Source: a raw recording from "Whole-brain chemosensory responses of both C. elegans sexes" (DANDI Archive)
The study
Adult C. elegans hermaphrodites and males (NeuroPAL strain with GCaMP6s in all neuronal nuclei) are held in the U-shaped trap of a microfluidic chip. Food, pheromone, odour, salt, osmotic and toxic cues flow past the nose in random order, each for 15 s followed by 45 s of buffer, to compare chemosensory responses across the brain between the sexes.

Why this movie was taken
It is one recording of many in that collection, not chosen for what it shows, and may be uneventful. One adult hermaphrodite (20220403_h2) gets 800 mM sorbitol (osmotic stress) from 15.0 to 30.1 s, its first presentation in the recording; buffer flows before and after. Left panel: whole field, head on the right (nose up), tail on the left, mid-body out of view; green is GCaMP6s (brighter means more calcium), magenta a calcium-insensitive red marker of neuronal nuclei. Small specks along the body can be gut autofluorescence. Right panel: the same head enlarged 2x, GCaMP6s alone in gray. Left-panel pixels are 0.4 µm. Spinning-disk volumes, maximum projection of 23 planes, so depth is lost; 160 frames, 0 to 59.77 s (about 0.38 s apart), excerpted from 4981 volumes. Contrast is fixed; motion and bleaching are uncorrected.

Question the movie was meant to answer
Does calcium in head or tail neuronal nuclei change around the sorbitol delivery or its removal, and if so where, when and in which direction?

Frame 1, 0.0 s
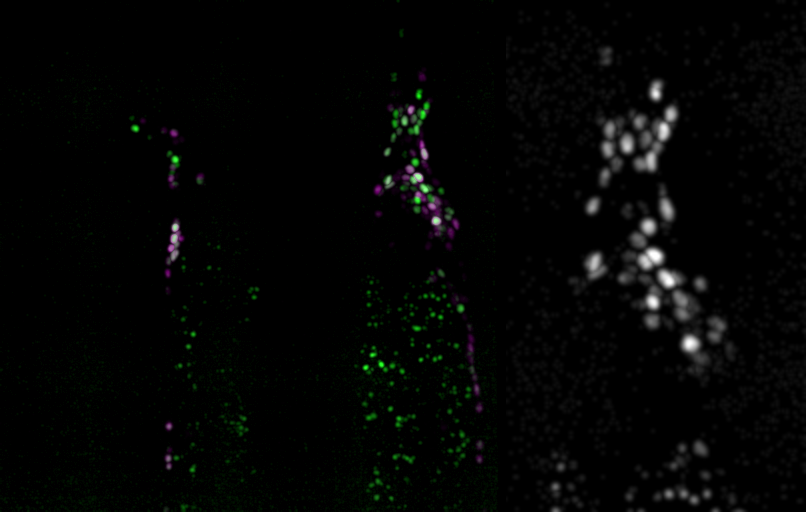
The head of this adult hermaphrodite holds most of her 302 neurons, and because GCaMP6s sits in their nuclei, each spot reports one cell's calcium. The forward cluster is probably the anterior ganglion with pharyngeal neurons. The sparser zone behind it fits the nerve ring, where neurites synapse but few nuclei lie, and the dense group further back fits the lateral and ventral ganglia. A file of red-marked nuclei running back from the head is probably ventral cord motor neurons, and the tail has its own small ganglia. The green-only specks in the trunk are mostly gut granules.

Sorbitol at 800 mM would draw water out of exposed tissue. In other work, the ASH nociceptors at the nose detect such hyperosmolarity through TRPV channels (OSM-9/OCR-2) and excite command interneurons such as AVA, driving reversal. The test is whether that signal appears here and spreads, perhaps as far as the tail, at onset or removal.

For now the nose is in buffer, 15 s before the cue. A few nuclei behind the nerve ring and a few in the tail are bright while many are dim, but one frame cannot separate high calcium from strong reporter expression, so this is only the baseline. No cell can be named from position alone.

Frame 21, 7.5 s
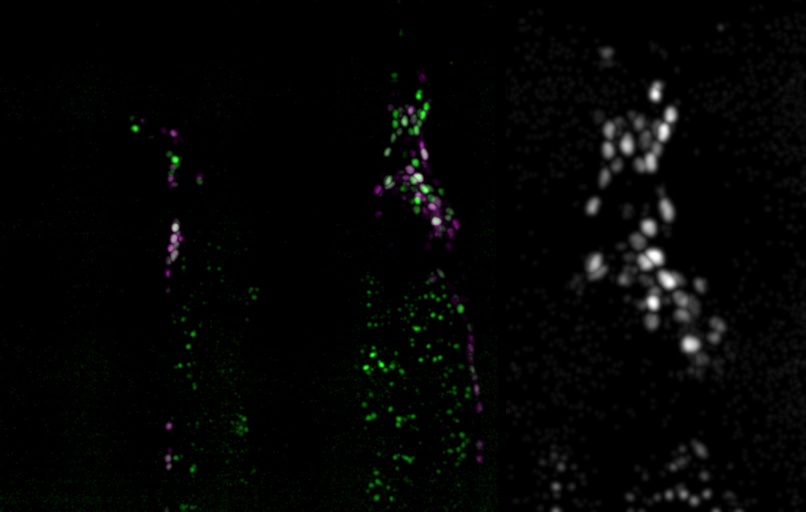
The nervous system has no cue to respond to yet, and most neurons hold a steady GCaMP6s level in buffer, but the baseline is not uniform. One nucleus in the anterior group loses nearly a fifth of its GCaMP6s within 7.5 s, and two neurons in the forward file of the tail, probably the pre-anal ganglion, fall by a similar amount. The calcium-insensitive marker also drops in the anterior cell and in one of the tail cells, though less. Part of the fading is therefore probably tissue moving out of the imaged depth, and a decline from earlier activity may add to it; the other tail cell's marker is too close to the top of the display to judge.

The brightest nuclei behind the nerve ring neither decay strongly nor pulse, so they more likely hold a sustained calcium level or express more reporter than sit at the peak of a transient. In other work, immobilised worms can switch spontaneously between forward and reversal command states, with groups of neurons rising or falling together. No such coordinated switch is visible here, though nuclear GCaMP6s would smooth brief activity. A rise or fall after 15 s will have to be judged against these slow drifts and against the marker.

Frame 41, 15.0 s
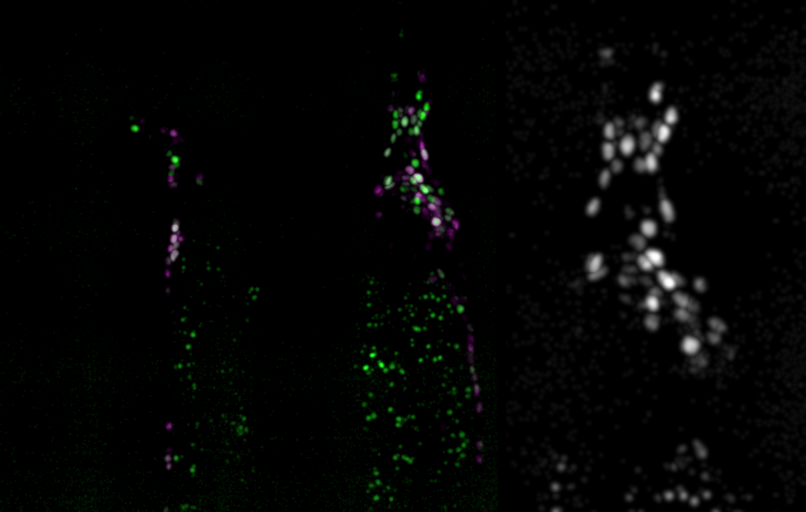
The nervous system reaches the cue without any coordinated switch, while the few fading nuclei keep fading. The anterior nucleus loses about another third of its GCaMP6s and the two neurons in the forward file of the tail about a quarter. Where the calcium-insensitive marker is readable it falls almost as much, so slow movement in depth probably explains most of this. The bright neurons behind the nerve ring stay bright and their dim neighbours stay dim. The tail makes one brief twitch of 0.2–0.3 µm near 9.5–10 s and recovers within about a second, probably a small muscle contraction, with no matching calcium change that I can separate from the movement.

The lack of a change at 15.0 s does not mean the worm ignores sorbitol, because this is only the nominal moment of delivery. The solution probably still has to replace buffer at the nose, and calcium entering a sensory ending must then depolarise the cell body and reach its nucleus before this reporter brightens. An ASH-like osmotic response should appear over the next second or few, and neurons near the top of the display range could hide a further rise.

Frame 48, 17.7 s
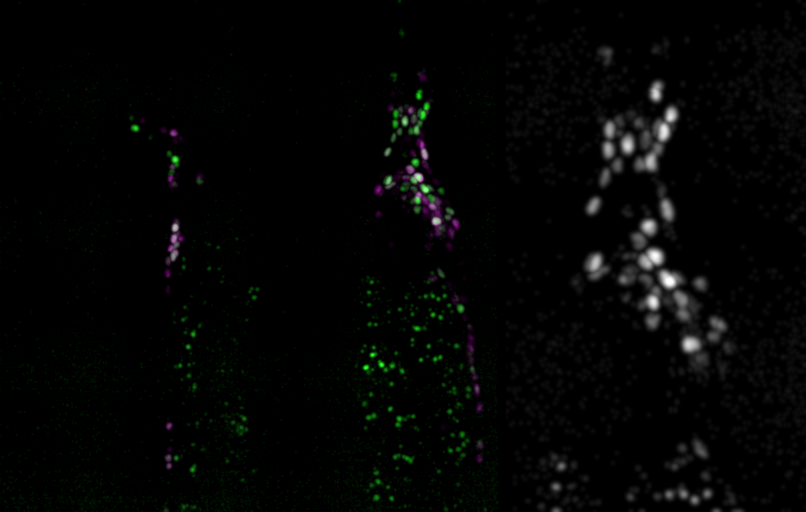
The worm shows a small mechanical change but no clear neural response in the first 2.7 s of nominal sorbitol delivery. The whole head steps sideways by about 0.06 µm at 15.4–15.8 s. A worm given only buffer makes the same step, so it most likely reflects the valve switching the flow. The back of the head also begins to slide toward the nose, by about 0.1 µm, too little to call an avoidance movement.

The bright neurons behind the nerve ring keep their GCaMP6s levels, and the anterior group and the tail add nothing clearly beyond the slow fading already under way. One dim cell behind the nerve ring brightens by about a seventh, but its calcium-insensitive marker rises more, so tissue moving in depth explains it better than calcium. In other work, ASH calcium rises soon after hyperosmotic solution arrives. The silence so far fits sorbitol that has not fully replaced buffer at the nose, or a response too small, or masked by overlapping or near-saturated nuclei, to see here. It argues against a fast, strong, brain-wide switch at the valve time.

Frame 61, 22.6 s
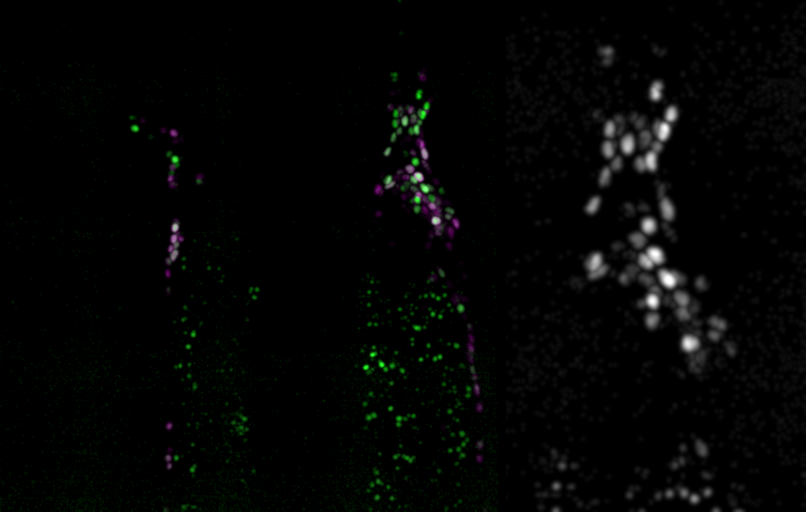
The worm's tissue is now visibly affected by the cue, though its neurons still give no clear widespread response. Halfway through sorbitol delivery the back of the head has slid about 0.3 µm toward the nose and the front about 0.2 µm. Worms of the same study given 450 mM NaCl, similarly hyperosmotic, slide the same way; those given buffer or 100 mM NaCl do not. Sorbitol has therefore probably reached this animal and begun to draw water from it; in other work, 400 mM sorbitol shrinks worms by about 15% almost at once [PMC12633729].

This movement also carries nuclei through the imaged depth. One dim neuron behind the nerve ring gains half in GCaMP6s while its calcium-insensitive marker more than doubles; at a second site the marker halves while GCaMP6s falls less than a tenth. Neither is good evidence of calcium. A faint nucleus at the rear edge of the posterior head group is different: its GCaMP6s is up by about 60% but its marker by only about 15%, so a calcium rise is possible there. The brightest neurons hold their levels. If ASH was excited, its drive has not visibly recruited a large group of command or motor neurons.

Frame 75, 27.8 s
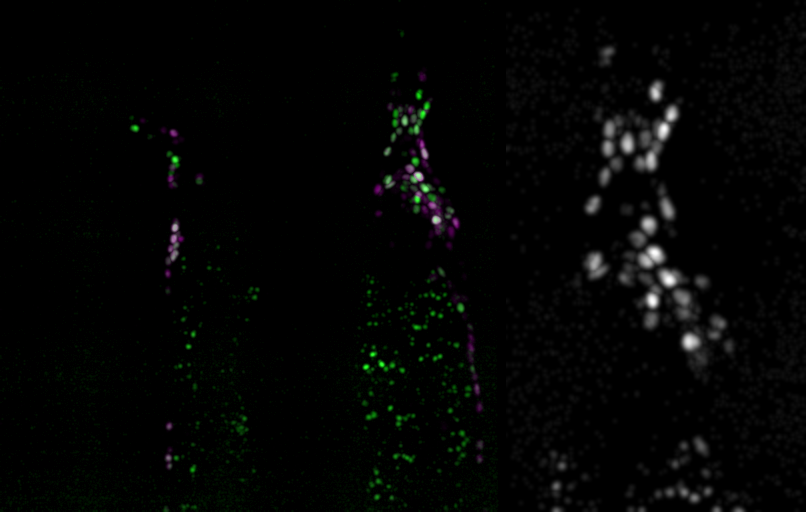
The worm continues to respond mechanically late in the cue: the back of the head has now slid nearly 0.6 µm toward the nose and the front about 0.3 µm, so the head is slightly compressed along its length. A steady creep over seconds fits gradual water loss better than a sudden withdrawal, although slow muscle contraction could contribute.

Most neurons still show no calcium change that can be separated from this movement. The exception remains the faint nucleus at the rear edge of the posterior head group. It flickers between volumes, but its average GCaMP6s has climbed to about twice the pre-cue level, while its calcium-insensitive marker is up only about 20%. That is the best candidate for a calcium rise so far. Its onset is too gradual to fix at 15 s, and a drift that began earlier would fit almost as well. The brightest neurons behind the nerve ring hold their levels, which argues against sorbitol strongly inhibiting a tonically active group. Exposure of the animal now seems likely, so the lack of a broad response is probably not simply failed delivery.

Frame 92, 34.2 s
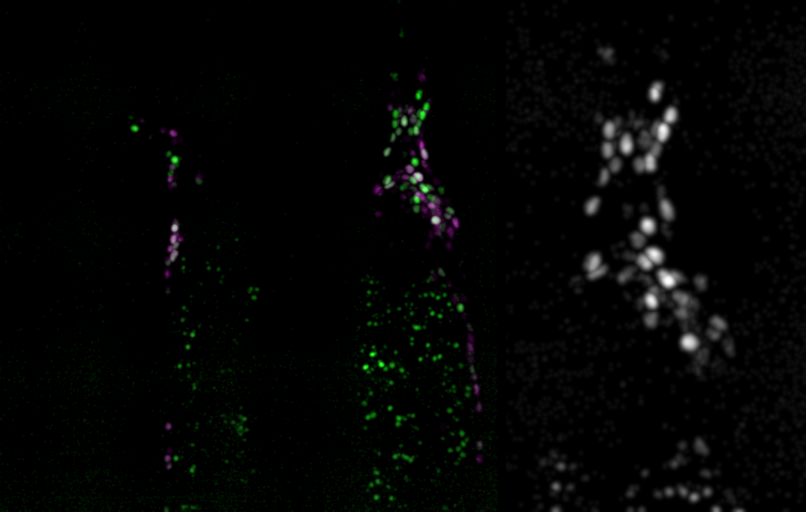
The worm's tissue reverses direction when buffer returns. The back of the head reaches its furthest shift toward the nose, about 0.7 µm, at 30 s and starts to return, while the front has recovered most of its smaller shift by 34.2 s. A reversal tied to removal supports an osmotic effect on the body, with water re-entering, rather than steady drift of the preparation.

No clear neural off response accompanies it. In the posterior head group, one moderately bright nucleus looks slightly dim and poorly outlined; the calcium-insensitive marker at this site, which had fallen by more than half during sorbitol, is recovering, so depth movement is the likely cause. Another dim neuron loses the extra GCaMP6s it showed during the cue as its marker falls too. The faint nucleus at the group's rear edge stays at about twice its pre-cue level, so whatever raised it does not relax with the tissue. The brightest neurons hold their levels within about a tenth. In other work, some chemosensory neurons brighten within seconds of a cue's removal; no strong rebound of that kind is visible, though a slower or weaker one remains possible.

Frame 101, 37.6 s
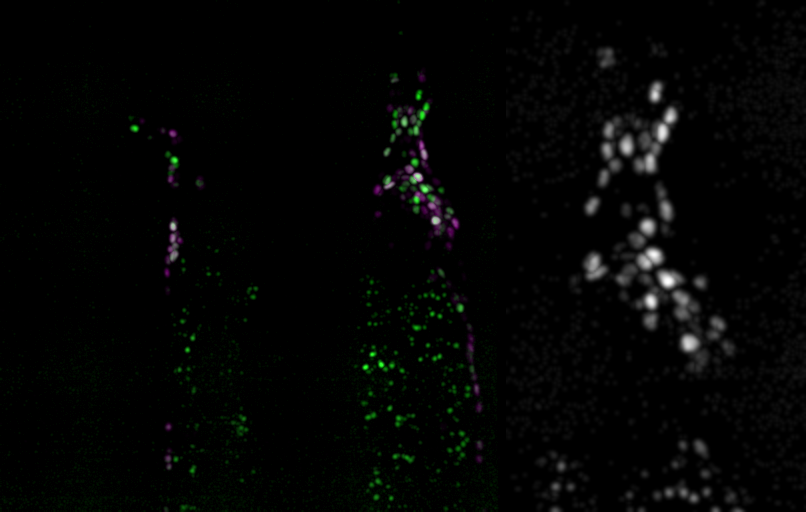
The most conspicuous change comes in the nucleus pair nearest the nose. Its rear member begins to brighten at about 35–36 s, 5–6 s after nominal removal, and by 37.6 s its GCaMP6s is nearly twice the earlier level. Its calcium-insensitive marker rises far more, from barely visible to clear, so this is not calcium alone: a strongly marked nucleus or other structure is probably moving into the imaged depth. Some real calcium rise could be hidden beneath that movement, but it cannot be called an off response.

In the posterior head group, the moderately bright neuron that looked dim at 34.2 s is well outlined again. Its GCaMP6s recovers by about a tenth and the marker there returns to its pre-cue level, which fits tissue relaxing as water returns rather than a new calcium event. The back of the head still lies about 0.5 µm nose-ward of its pre-cue place. The brightest head neurons hold their levels. The tail twitches by about 0.3 µm at 37.6 s, much like the earlier twitch near 9.5 s. No wider circuit is visibly recruited.

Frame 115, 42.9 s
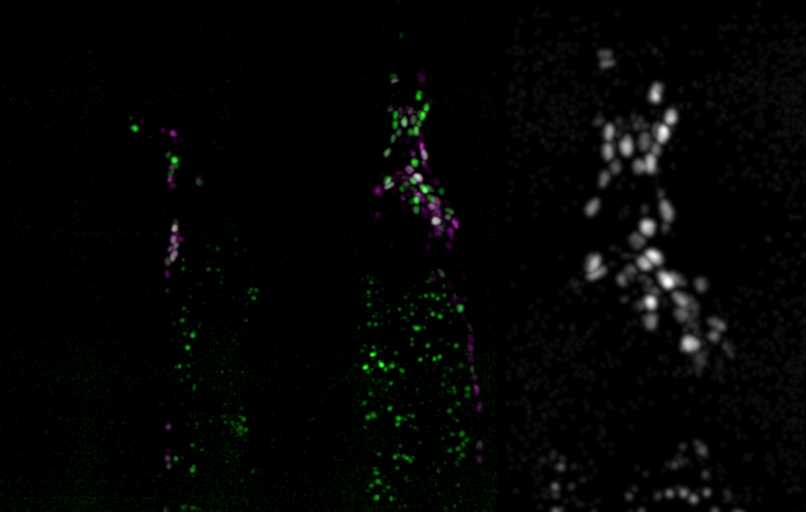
The rear nucleus of the pair nearest the nose reaches about 2.4 times its earlier GCaMP6s level almost 13 s after nominal sorbitol removal. Its calcium-insensitive marker has climbed even more steeply and is now strong, so movement of a marked structure into the imaged depth remains the better reading. Its partner, only about 2 µm away, shows no comparable GCaMP6s rise.

The posterior head neuron that recovered at 37.6 s simply holds its pre-cue level, as expected if the tissue has settled. The back of the head is now within about 0.25 µm of its pre-cue place and the front has passed it, so the body has largely recovered from the cue. In the tail, three nuclei of the forward file dim further, with the marker falling alongside, which points to that part of the worm leaving the imaged volume. The faint nucleus at the rear edge of the posterior head group stays near twice its pre-cue level. The brightest head neurons remain bright, with only slight losses. There is no delayed switch in command state or avoidance movement, although weak activity in crowded or near-saturated neurons could still be hidden.

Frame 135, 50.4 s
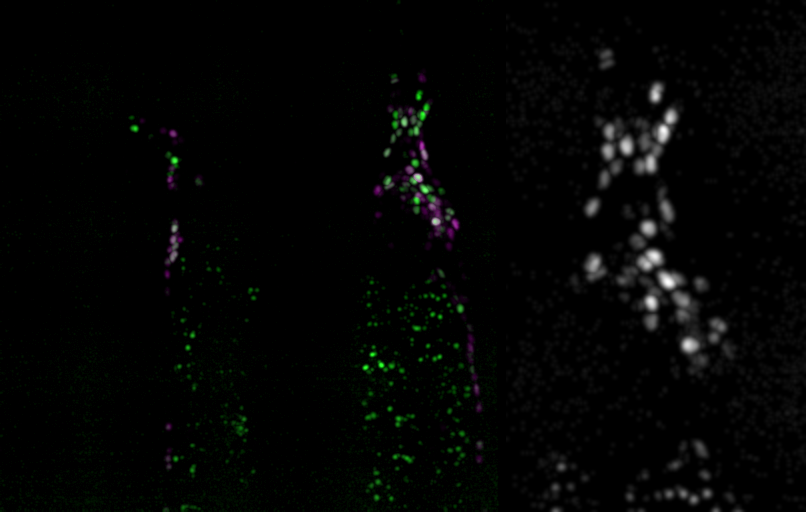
The nervous system shows no delayed, widespread calcium response about 20 s after nominal sorbitol removal. The rear nucleus of the pair near the nose starts to fade: its GCaMP6s drops from about 2.4 to 2.0 times the earlier level while its calcium-insensitive marker loses more than a third. A structure drifting back out of the imaged depth would do this. The brightest neurons behind the nerve ring slip by a few per cent, and three nuclei in the forward file of the tail keep dimming together with their marker.

The back of the head has returned to within about 0.2 µm of its pre-cue place, so most of the shift caused by the cue has reversed within 20 s. That is too fast for the slower arm of osmotic recovery known from other work, in which worms make glycerol over hours; passive return of water, or relaxation of muscle, is more likely. Gut granules stay steady throughout, so the dimming of tail and head nuclei is not a loss of illumination. What the movie weighs against is a strong, lasting, brain-wide after-effect of this cue.

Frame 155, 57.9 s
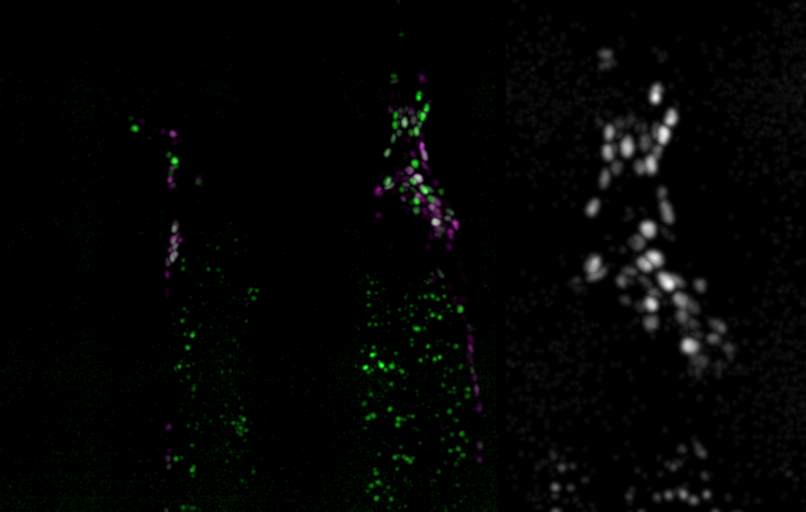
The worm's body has recovered from the cue almost 28 s after nominal sorbitol removal, but not every nucleus is back at its starting brightness. The back of the head lies where it did before the cue. The rear nucleus of the pair near the nose has faded to about 1.2 times its earlier GCaMP6s level as its calcium-insensitive marker fell, so its excursion lasted roughly 20 s. Three nuclei in the forward file of the tail have lost half or more of their pre-cue signal and the anterior nucleus that faded from the start is at about a third, all with marching losses of marker. The brightest head neurons are 5–25% dimmer. The faint nucleus at the rear edge of the posterior head group is still about twice as bright as before the cue, with its marker up about 40%.

For this presentation, then, neither sorbitol onset nor removal evoked a clear, widespread calcium change. The animal was probably exposed, since its head was compressed and released with the cue. A response in ASH or a few other neurons could still be hidden by crowding, near-saturated nuclei, movement in depth or the slow nuclear signal. Traces corrected for motion in depth, from identified nuclei and repeat presentations, would separate these.

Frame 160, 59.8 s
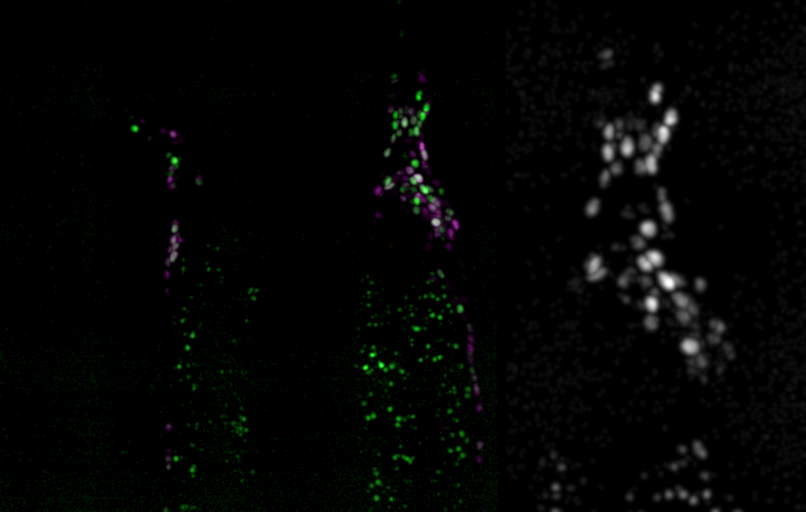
The nervous system shows no further calcium change in the last 2 s, nearly 30 s after nominal sorbitol removal. The anterior group, the bright neurons behind the nerve ring and the tail ganglia keep the levels they had at 57.9 s. A few faint nuclei near the nerve ring and at the rear of the posterior head group become clearer or fainter between volumes, but none keeps rising or falling, so noise or slight depth shifts explain them better than a late response.

Steady nuclear GCaMP6s shows only the lack of a visible change; the circuit could be holding one command state throughout, with some neurons tonically active. Either way, this sorbitol presentation did not visibly switch a large group of head or tail neurons, though it did shift the tissue itself, and a weak response in a few neurons is still possible.

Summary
Each spot is a neuronal nucleus whose GCaMP6s reports that cell's calcium. In other work, hyperosmotic solution excites ASH [PMC10050701], which drives command interneurons and promotes reversal.

In this worm the clearest response to the cue is mechanical. During sorbitol the back of the head slid about 0.7 µm toward the nose and the front about 0.3 µm; both reversed after 30 s, and the back was in its old place by 57 s. Two other worms of the study (males) given 450 mM NaCl shifted the same way, but worms given buffer or 100 mM NaCl did not, and one given food showed only a small shift at the front that did not involve the back of the head. Water loss is the probable cause; 400 mM sorbitol shrinks worms by about 15% in other work [PMC12633729].

Most bright neurons held their pattern, with slow losses of 5–25%. Several nuclei did change: an anterior nucleus and three in the forward file of the tail faded, starting before the cue in most of them; a nucleus near the nose brightened from about 36 to 55 s; and a dim neuron behind the nerve ring brightened during sorbitol. In these the calcium-insensitive marker changed in the same direction, so movement in depth explains much of it.

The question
The movie answers this only partly. No widespread calcium rise or fall in head or tail followed sorbitol onset or removal. The best candidate is one faint nucleus at the rear edge of the posterior head group: GCaMP6s doubled by about 28 s and stayed high after removal, while its marker rose 20–40%. Its onset could be anywhere from about 3 to 17 s, so the link to the cue is not established. The dim neuron behind the nerve ring rose by up to half during sorbitol and fell afterwards, but its marker rose more. The nose nucleus rose 2.4-fold starting 5–6 s after removal, but its marker rose far more. The worm was probably exposed, since its tissue moved with the cue, though this does not prove full strength at the nose. Responses in ASH or a few other neurons could be hidden by overlap, near-saturation, movement or slow nuclear signals.

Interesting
1. The head was compressed lengthwise during hyperosmotic cues and released afterwards. Confidence in the movement is high, and in water loss as its cause moderate; slow muscle contraction is the main alternative. Repeating it in paralysed worms, and with sorbitol given at several strengths, would test this.

2. Marker and GCaMP6s changed together in several nuclei, so the cue itself creates false calcium signals by moving cells through the imaged depth. Confidence is high. Volumes registered in depth, with ratios to the marker, would remove it.

3. A faint posterior head nucleus doubled its GCaMP6s with little change in marker. Confidence that calcium rose is low to moderate, and that sorbitol caused it low. Its NeuroPAL identity and repeat presentations would decide.

4. A strong nociceptive cue evoked no visible brain-wide switch although the tissue responded. The worm may have been in an unresponsive state, or responded only in its sensory neurons. Confidence in the lack of a large switch is moderate, and in any cause low. Identified ASH and AVA traces would distinguish them.

